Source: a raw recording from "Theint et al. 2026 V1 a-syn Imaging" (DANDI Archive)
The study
Lewy body dementias involve alpha-synuclein aggregates in cortical neurons and impaired visual perception. Thy1-jRGECO1a mice were injected in primary visual cortex (V1) with alpha-synuclein pre-formed fibrils, which seed aggregates, or a control solution, and imaged awake through a cranial window over the following months.

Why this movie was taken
It is one of many recordings, from several mice and months, made to measure spontaneous and visually evoked activity. Here the mouse is head-fixed before a black screen, 3 months after injection, with no visual stimulus; the file does not say which injection it received. Two-photon imaging, upper layers of V1. jRGECO1a brightens in neurons and their processes when they fire; it does not report aggregates. Left: fluorescence, fixed contrast. Right: same field, dF/F against each pixel's 30th percentile in this clip, 0% black to +80% white; faint flickering grain is photon noise. Excerpt of raw frames 2116-2715 of 3000 (10 Hz), 4 averaged per frame (0.4 s), so brief events are blurred; 0-59.6 s, 150 frames. Pixels 1.1 µm, about 410 µm per panel. Frames were rigidly aligned; motion in depth and bleaching are uncorrected. The clip was not chosen for content.

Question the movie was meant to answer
What spontaneous activity, if any, occurs in this field of V1 without visual stimulation, in which cells, when, and how is it distributed?

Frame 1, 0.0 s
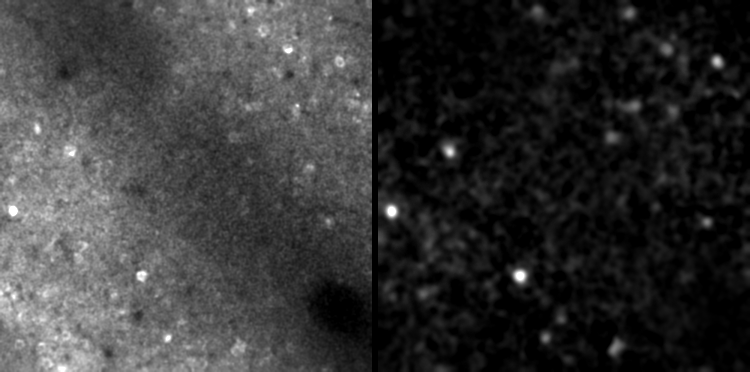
These are excitatory neurons, mostly pyramidal cells, in the upper layers of an awake mouse's V1, the population in which Thy1 usually drives expression. Spikes open voltage-gated calcium channels, and the calcium that enters binds jRGECO1a and brightens it; pumps and buffers then clear it fast. In V1 of anaesthetized Thy1-jRGECO1a mice the signal halves within about 0.11-0.18 s of a response [PMC6181368], less than one 0.4 s frame, so a single burst is nearly over by the next frame and a soma that stays bright for a second has probably kept firing. Several somata appear as rings because the indicator fills the cytoplasm and is exported from the nucleus, while the hazy glow between them is neuropil, the mixed dendrites and axons of many cells. A broad dim band crossing the field is probably the shadow of an overlying vessel, so neurons beneath it may be under-detected.

With the screen black, the recording asks what the circuit generates from recurrent, thalamic and arousal-related input. Fibril-seeded aggregates could alter that activity, but they are invisible here and the injection is unknown.

At this moment activity is sparse. Two well-separated somata are strongly above their own baselines, a few others, including one near the vessel shadow's far side, are moderately raised, and most cells and the neuropil stay near baseline. Because the clip opens mid-recording, these cells may already be decaying from earlier firing.

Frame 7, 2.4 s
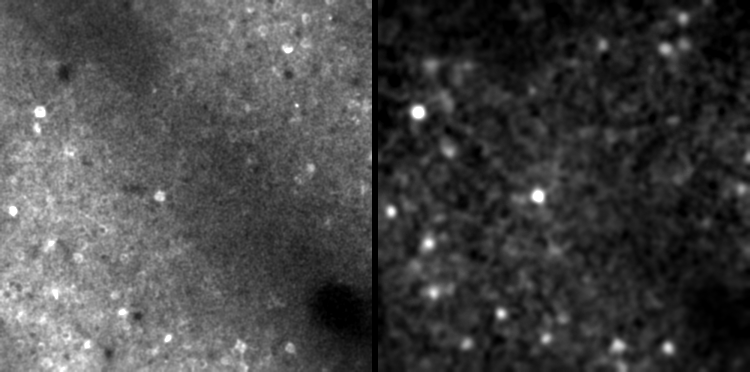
Activity passes from one sparse set of neurons to another, and by 2.4 s the population begins to rise more broadly. The strongly active lower soma stays near its peak until 0.8 s, then falls to about a third of it by 1.6 s. That is slower than the indicator's own decay, so its firing probably tapered off rather than stopping at once. The cell at the left edge fades only partly and is still strong at 2.4 s, so it probably kept firing at a lower rate.

Meanwhile a soma beside the vessel shadow goes from faint at 1.2 s to strong at 1.6 s and stays high, which suggests sustained or repeated spiking. Another, toward the upper left, jumps between 2.0 and 2.4 s, while several scattered cells below build up more slowly. They show no orderly spread from neighbour to neighbour.

At 2.4 s the neuropil also lifts faintly across much of the field. This could be shared synaptic or axonal input, perhaps linked to arousal, but one frame cannot exclude a small shift in depth.

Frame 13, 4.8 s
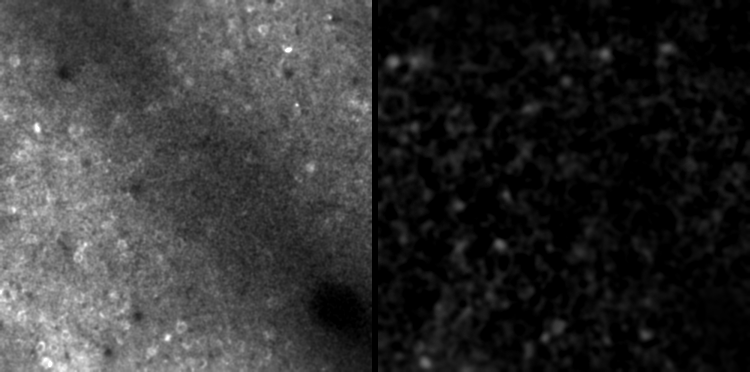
The population's shared rise peaks at 3.6 s and then winds down, and by 4.8 s both somata and neuropil are at or near their lowest level so far. The strong cells at the upper left and beside the vessel shadow fall steeply between 2.8 and 3.2 s, before the neuropil peaks, so their firing stopped on its own schedule. Other neurons take over briefly: a soma below the upper-left cell peaks at 3.2 s, and two in the lower left appear at 4.0 s and are largely gone by 4.8 s. The active set keeps changing, with no visible wavefront.

The neuropil stays raised until about 4.0 s, most visibly in a lower-left patch, then drops across the field, perhaps because shared synaptic or arousal-related drive was withdrawn. A ring-shaped soma near the bottom is strong at 3.6 s, fainter but still outlined at 4.0 s and stronger again at 4.4 s, which fits two bursts in an indicator that clears this fast. However, the set of visible rings also changes between 4.0 and 4.8 s, so the imaging plane probably moved then and part of the final dimming may not be neural.

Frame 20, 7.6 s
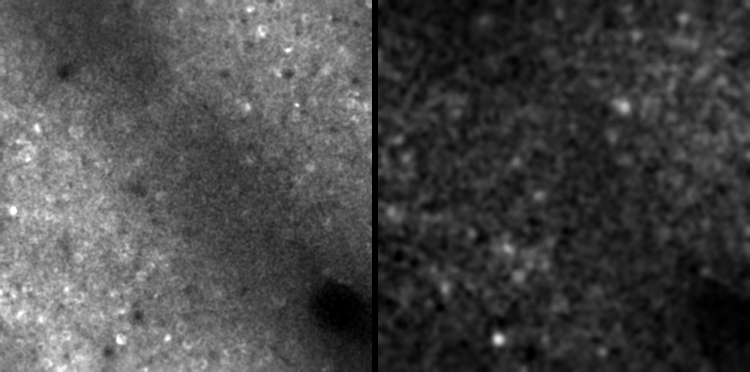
Sparse, asynchronous firing continues until 7.2 s, then an abrupt rise spans somata and neuropil. Individual neurons take overlapping turns: of two neighbouring somata beyond the vessel shadow, one is already up at 5.6 s and the other joins at 6.0 s and outlasts it, so they overlap without starting or stopping together. A lower soma is moderately raised at 5.2-5.6 s, near baseline at 6.0-6.4 s and raised again at 6.8-7.2 s, consistent with repeated bursts.

By 7.6 s the neuropil brightens almost everywhere, except in the darkest vessel profile, while a soma beyond the shadow and another near the bottom become strong. Shared recurrent or arousal-linked input could drive this. The repeatedly active lower soma and a left-edge cell lose about half their signal in the same step, which an indicator that halves in under 0.2 s can do once firing stops. But different rings become visible in the fluorescence as the neuropil rises. The imaging plane therefore probably shifted, perhaps as the mouse moved; movement often accompanies arousal, so both could be present.

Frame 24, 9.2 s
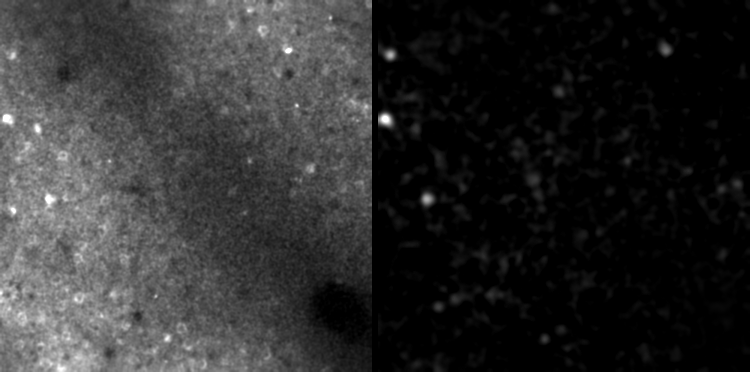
The shared rise peaks at 8.0 s, when the neuropil is brightest and several separated somata, at the left edge, in the lower left and beside the vessel shadow, are strongly raised together. Common synaptic or arousal-linked drive could recruit such a scattered set. The left-edge cell then fades stepwise until 8.8 s, slowly enough that it probably kept firing for a few tenths of a second. The lower-left and vessel-side cells lose more than half their signal by 8.4 s, as expected if they fired one burst and cleared it. The altered set of rings persists at 8.0 s, so the peak itself may still be partly a matter of depth.

A different set follows: two somata at the upper left edge and one below them become strong by 8.8 s. They stay clear at 9.2 s, although the neuropil collapses to or below baseline almost everywhere. Their persistence favours continued firing in those neurons, independent of the shared signal. By 8.8 s the earlier rings have largely returned while the neuropil is still high, and they stay in place through the collapse. A depth shift is therefore a weaker explanation for this dimming than for the rise, and withdrawal of common input is plausible.

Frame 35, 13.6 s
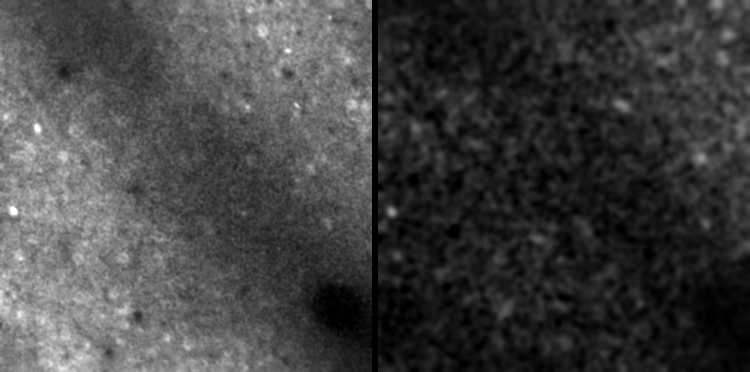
Individual neurons fire brief, separate bursts until 12.8 s, with no shared rise; by 13.6 s a diffuse rise appears. A soma near the bottom is strong at 10.0-10.4 s and back near baseline by 10.8 s, when the whole field dips for one frame. Its ring remains visible and it stays low when the field recovers, so the fall mainly reflects the end of firing and calcium clearance. To the left of the vessel shadow, another soma becomes very strong at 11.6 s, holds there until 12.4 s and falls by more than half at 12.8 s. A plateau that outlasts the indicator's decay several times over means sustained firing. An upper left-edge cell is active at 11.2-11.6 s, wanes, and peaks again at 12.8 s, so it burst twice while its neighbours mostly take single turns.

At 13.6 s the neuropil brightens broadly, most beyond the shadow toward the upper right, with few strong somata. Shared input is possible, but many rings soften together and their pattern changes, so movement of the brain probably explains much of this. The upper left-edge cell dims over two frames and its body stays visible, so it more likely stopped firing.

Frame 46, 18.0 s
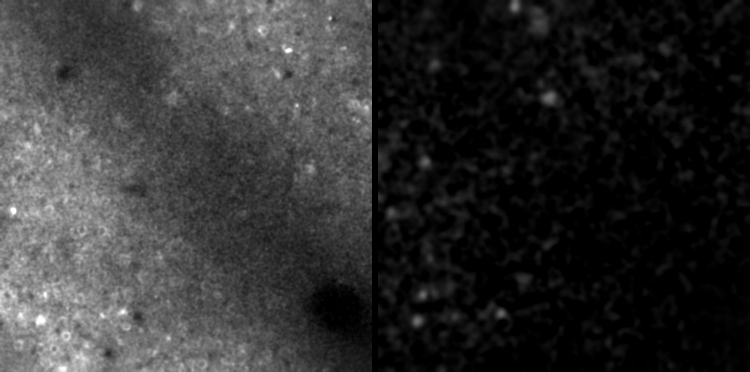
Sparse firing reappears at 14.0 s, when two left-side neurons about 35 µm apart are strong together as the diffuse signal falls, and a second shared rise peaks at 16.4 s. Two nearby somata beyond the vessel shadow take separate turns, one at 14.0-14.4 s and the other at 15.2 s. At 16.0 s a lower-left cell and a lower soma are both strongly raised, and by 16.4 s several lower-left cells and one near the top have joined while the neuropil brightens. Common synaptic or arousal-linked input could recruit so scattered a group.

The shared signal then comes in pulses: it drops by 16.8 s, returns more weakly at 17.2 s and has gone by 17.6-18.0 s. The top cell and one lower soma rise, drop and rise with it, while a lower-left soma fires strongly only at 16.8 s and the lower left-edge cell stays raised through 17.6 s. The two strong cells of 16.0 s lose more than half their signal in one frame, as expected for a brief burst. Rings are exchanged gradually between about 14 and 17 s, so the plane drifted slowly in depth. That drift changes which cells can be seen, but it is too gradual to explain each pulse. A few scattered somata remain moderately raised at 18.0 s.

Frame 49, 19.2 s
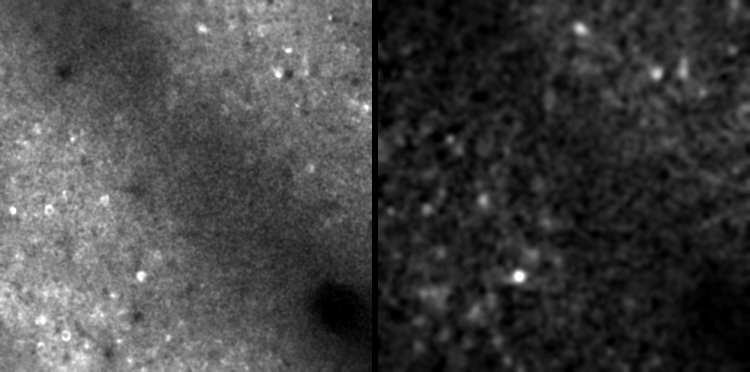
V1 stays nearly quiet until 18.8 s, then a scattered set of neurons and the neuropil rise together by 19.2 s. At 18.4 s one lower soma beside a small vessel profile brightens strongly while the field is otherwise near baseline, so a brief burst in that cell is more likely than shared drive. It has lost more than half its signal by 18.8 s, the course expected of a burst that is over within one frame.

At 19.2 s a different lower soma is strongest, joined by one near the top and two neighbours beyond the vessel shadow. One of these, beside a small vessel profile, was already faintly raised at 18.8 s; its stepwise build-up favours real firing. Common synaptic or arousal-linked input could explain the wider recruitment. Several left-side rings become clearer at the same moment, but they were already outlined and lie where they were, so they probably brightened rather than moved into view. Fine oblique streaks in the right-hand neuropil leave room for some sideways movement within the frame.

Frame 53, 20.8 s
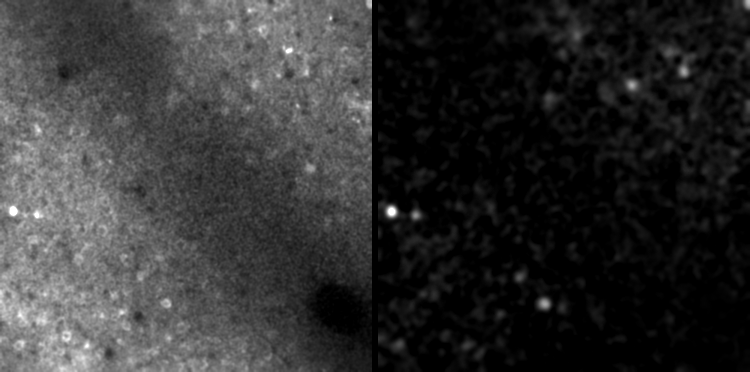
Shared activity subsides, while a few neurons carry on with their own firing. The neuropil falls between 19.2 and 20.0 s, lifts slightly at 20.4 s, then is very low by 20.8 s, most clearly on the left. The lower left-edge cell does the opposite: its calcium builds in steps from faint at 19.2 s to strongest at 20.8 s. An indicator that clears between frames can only climb like this if firing continues and increases. A neighbour roughly 25 µm away is raised only at the end.

The strong lower soma stays near three-quarters of its peak until 20.0 s and drops by more than half at 20.4 s. Clearance alone would have emptied it by 19.6 s, so it probably fired for most of a second and then stopped. A second soma about 40 µm away jumps at 20.4 s and is dimmer by 20.8 s with its ring still visible, consistent with a brief burst. Again, neighbours fire at different times.

A lower-left cell appears only at 20.4 s and a soma near the bottom peaks there. The surrounding rings do not change, so brief bursts are the simpler explanation.

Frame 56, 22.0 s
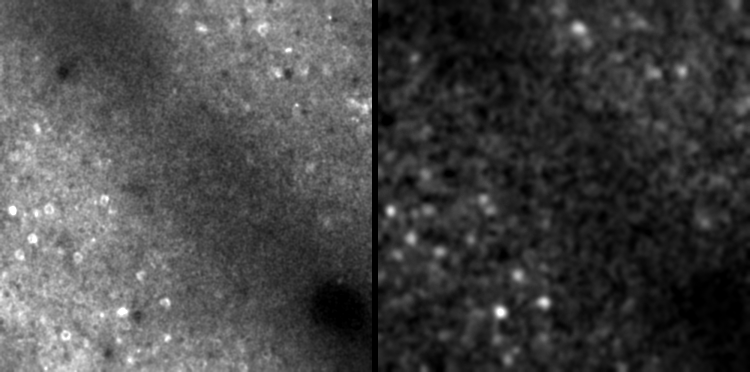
Activity passes through three different sets of neurons in little over a second, then joins a shared rise. At 21.2 s the strong lower left-edge cell and the lower somata drop, while cells along the top and upper-left edges brighten together with the neuropil around them. Some of these bodies look smeared, so sideways movement may contribute to that upper brightening. By 21.6 s they have mostly faded, the neuropil is low, and a lower soma beside a small vessel profile becomes very strong. It stays nearly as bright at 22.0 s, which implies continued firing. A left-side soma peaks with it but falls faster, as after a single burst.

At 22.0 s the neuropil lifts broadly and many scattered somata are raised, consistent with common synaptic or arousal-linked drive. The lower left-edge cell and one lower soma, both active at 20.8 s, come up again together, and many left-side rings brighten at once. These cells stay faintly outlined in the same positions at 21.2-21.6 s, so renewed firing explains their return better than a plane that moved away and came back.

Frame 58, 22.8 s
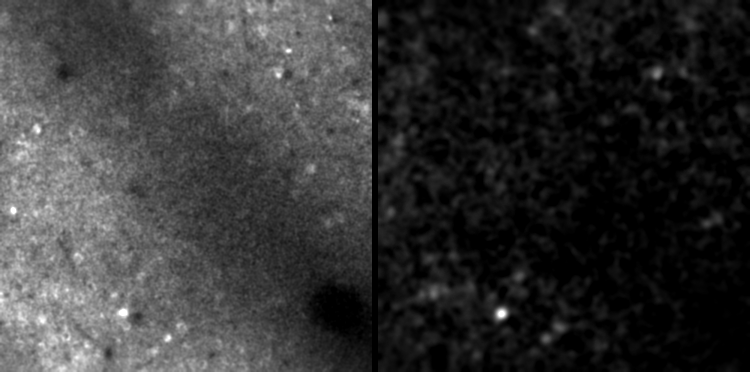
The shared rise collapses within about 0.4 s, leaving V1 nearly quiet by 22.8 s apart from a few neurons. The neuropil and most left-side somata drop sharply by 22.4 s, and the neuropil falls further by 22.8 s. The left-side rings dim where they are rather than giving way to others, so loss of common drive followed by rapid calcium clearance is a plausible cause.

The strong lower soma beside the small vessel profile falls to about a third at 22.4 s, then is very strong again at 22.8 s. With an indicator that clears this fast, that is best read as two bursts separated by a pause of a few tenths of a second; a neuropil that keeps falling while the cell returns argues against shared drive for the second.

Beyond the vessel shadow, one of two neighbouring somata is slightly stronger at 22.4 s and still raised at 22.8 s, while the other fades stepwise. Their different courses in the same small area favour separate firing.

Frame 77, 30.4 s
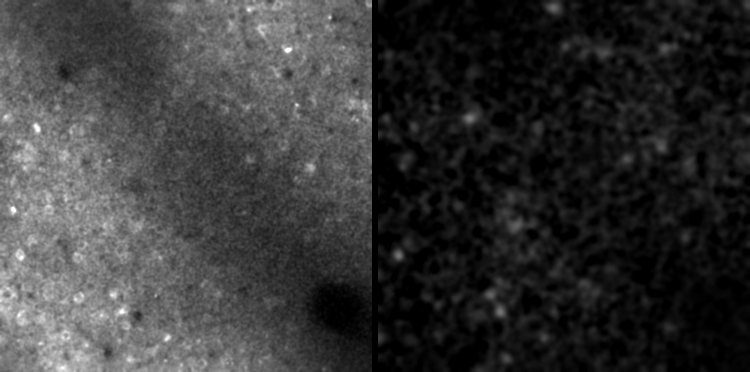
V1 keeps firing sparsely and in changing combinations, with one fuller recruitment at 28.8-29.2 s and few active somata left by 30.4 s. The strong lower soma is very strong at 23.2 s and gone by 24.0 s, when two upper-right neurons and a lower-left one are raised; it returns from 25.2 s and bursts strongly at 25.6 and 26.8 s over modest neuropil. At 28.0 s a cluster of lower somata lights up. By 29.2 s these have dimmed, and widely separated cells, including one beyond the vessel shadow, are strong while the neuropil rises only modestly. That favours selective firing over field-wide drive.

Some cells recur together: two left-edge somata about 75 µm apart are raised at 26.4 s, weak at 28.0 s and raised again at 29.2 s. The rings around them do not change over that time, so shared input is more likely than a returning depth. The neuropil reaches its fullest level at 30.0 s, just after the somata have faded, and is still partly raised at 30.4 s. Between 29.2 and 30.4 s, however, many left-side rings become newly clear and a bright upper-right body vanishes, so the plane moved in depth and shapes this final change. A faint diffuse patch persists in the lower left-centre, perhaps local neuropil activity.

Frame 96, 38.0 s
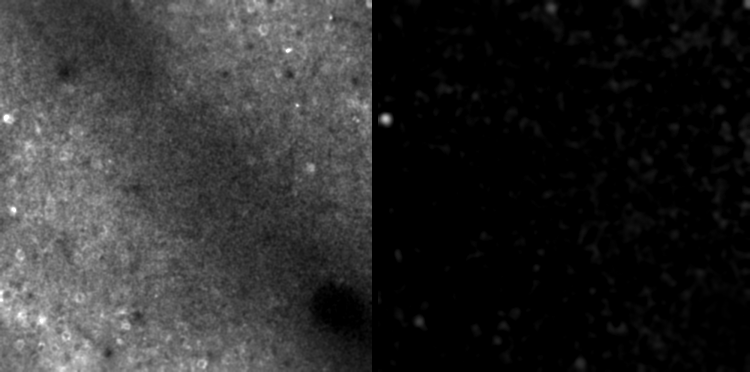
V1 falls almost silent, and the whole field reaches its dimmest point at 32.0 s; from 34.0 s a handful of neurons on the near side of the vessel shadow fire in turn. Fluorescence dips about 17% below its usual level at 32.0 s and again, almost as far, at 36.0 s, each time recovering within a frame. The rings stay sharp and in place through these dips, so a depth shift is unlikely. Genuine quiet could contribute, but inactive rings lose contrast too, so less light reaching or leaving the tissue may explain part of it.

At 34.4 s an upper left-edge cell, distinct from the lower one active earlier, and a soma to its lower right are raised while the neuropil lifts modestly. At 35.2 s a soma near the shadow bursts very strongly against low neuropil and fades over the next two frames. It is strong again at 36.8-37.2 s, when a neighbour about 30 µm away joins, fainter than it. Unlike some earlier neighbours, this pair is active together, perhaps through shared local input.

By 38.0 s both have faded, and the upper left-edge cell is strong again against low neuropil, a second burst in a cell whose surroundings have not changed.

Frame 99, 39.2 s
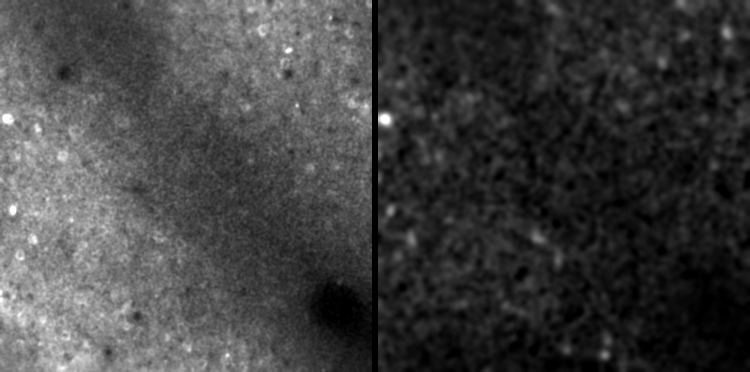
V1's neuropil lifts diffusely by 38.4 s and stays raised through 39.2 s, but it recruits few somata strongly. Shared synaptic or arousal-linked input, too weak to make most neurons burst, could produce this pattern. The scattered somata raised along with it, on the left at 38.4 s and in the lower left and upper right by 39.2 s, are mostly modest.

The left-edge cell follows its own course: it dims at 38.4 s, is near baseline at 38.8 s, when the neuropil is still raised, then becomes by far the strongest soma at 39.2 s. Its stepwise fall is a plausible clearance course, and the jump suggests another burst. Another left-edge body lower down stays visible in fluorescence throughout, which favours real firing somewhat. However, a group of left-side rings is sharp at 38.4 s and largely replaced by others by 38.8 s, so the imaging depth probably shifted, which could explain part of both the neuropil lift and this cell's return.

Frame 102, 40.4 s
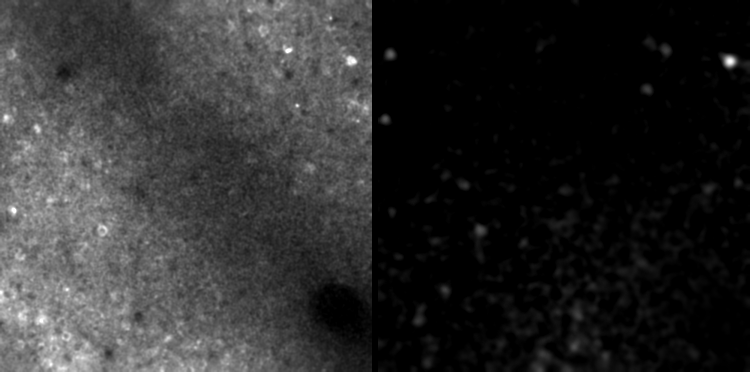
V1's shared signal drains away in two steps while individual neurons keep their own timing. The neuropil loses most of its rise by 39.6 s, yet the upper left-edge cell stays very strong through 40.0 s. Because the indicator clears between frames, only continued firing could hold it there, which strengthens the case for the burst at 39.2 s and excludes passive pickup of the diffuse signal. Three lower-left somata brighten only around 39.6 s, consistent with brief bursts.

Toward the upper right, two neighbouring somata are moderately raised at 40.0 s; by 40.4 s one has become the strongest in the field and the other has faded, again suggesting separate firing.

By 40.4 s the upper left-edge cell loses most of its signal, as expected once firing stops, and the neuropil falls close to or below baseline, more completely in the upper half. A left-centre ring brightens with a short process, probably a dendrite, beneath it. The other rings stay sharp and in place through this drop, so a depth shift is unlikely. But the dimming is faster and more general than the change in any one cell, so it remains weak evidence of silence.

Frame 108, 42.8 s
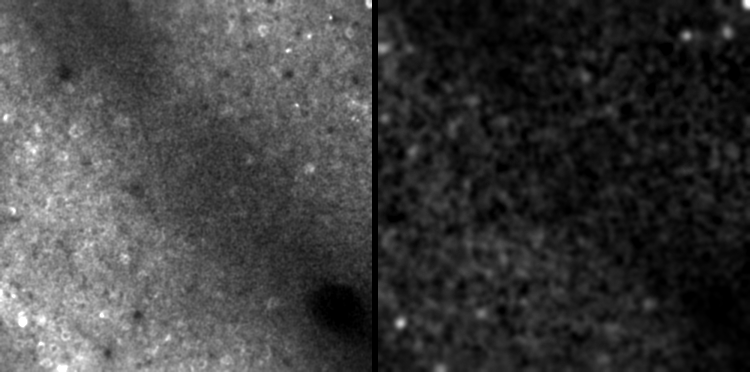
V1 goes through about two seconds of near-silence, broken by one weak diffuse lift, before a shared rise spreads across the field at 42.8 s. The strong upper-right soma is almost gone by 40.8 s, as expected for a brief burst in an indicator that halves in under 0.2 s. Two lower-left somata are raised then and near baseline by 41.2 s; the upper one's ring stays visible, so a brief burst there is plausible.

The neuropil is at its floor at 41.2 and 42.0 s, with a modest rise between them at 41.6 s, strongest beyond the vessel shadow. Rings in the lower left and one near the top stay visible throughout these lows, so the imaging plane was steady and at least some of the quiet is probably real.

At 42.8 s the neuropil lifts in a single step of about 15%, most on the near side of the shadow, yet few somata are strong. One, in the lower left, was already faint at 42.4 s, favouring real firing. The left-side rings are the same ones seen before the rise. Shared synaptic or arousal-linked input, too weak to make most neurons burst, could therefore drive it, although a change in light affecting the whole field cannot be excluded.

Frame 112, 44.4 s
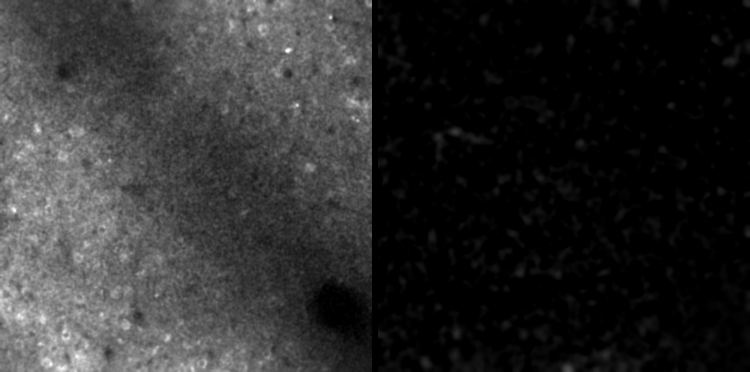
V1's shared rise lasts about a second, then collapses across the field between 43.6 and 44.0 s and stays very low at 44.4 s. While the neuropil is raised, the active somata keep changing. The lower-left cell that was strong at 42.8 s is gone by 43.2 s, when a soma nearer the vessel shadow becomes strongest. That cell is weaker by 43.6 s while its ring remains visible, so a brief burst is plausible, and a neighbour roughly 25 µm away rises as it fades. A soma below them stays moderately raised, and the upper left-edge cell becomes the strongest at 43.6 s, which fits repeated firing during common synaptic or arousal-linked drive.

Loss of that drive could quiet the network, and the indicator clears fast enough for somata and neuropil to fall together within 0.4 s. The left-side bodies dim but their rings stay in the same places, so a depth shift is not needed to explain the drop. At 44.4 s a faint, thin, branched structure appears left of the shadow, probably a dendrite, either briefly active or made visible by a very small movement.

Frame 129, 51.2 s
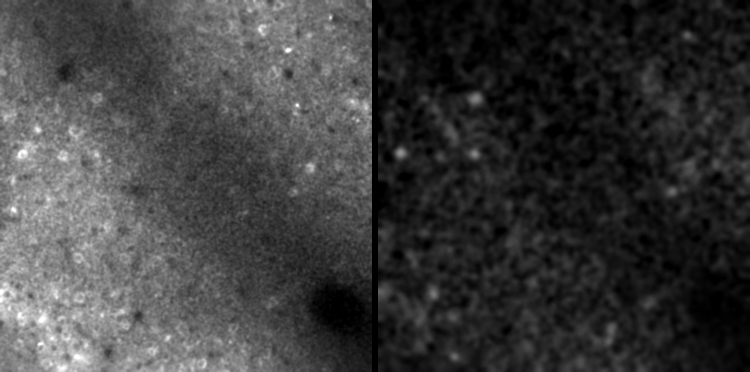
V1 flickers between brief lifts and near-silence, while a few neurons fire selectively. Two or three lower-left neurons are weakly raised at 45.6 s, the neuropil lifts at 46.0 s, and by 46.8 s it is almost at its floor, with only a cell at the right edge still faintly active. It then hovers at low levels, nearly disappears again at 50.4-50.8 s, and jumps across the whole field at 51.2 s, the steepest rise of the clip so far. These repeated recoveries rule out steady bleaching as the cause of the lows. The rings keep their positions throughout, so depth shifts are an unlikely cause too. Common input arriving in pulses could explain the lifts, although a change in light affecting the whole field would look similar.

Two upper-right somata take single turns, one at 47.6 s and the other at 48.0 s. By 48.8 s the upper left-edge cell, a soma near the bottom and one left of the vessel shadow are raised. The left-edge cell stays active through 50.0 s, which favours continued firing; the bottom soma falls to about half at 49.2-49.6 s and recovers at 50.0 s, a second burst. The third returns at 51.2 s with two left-side somata, again probably a new burst.

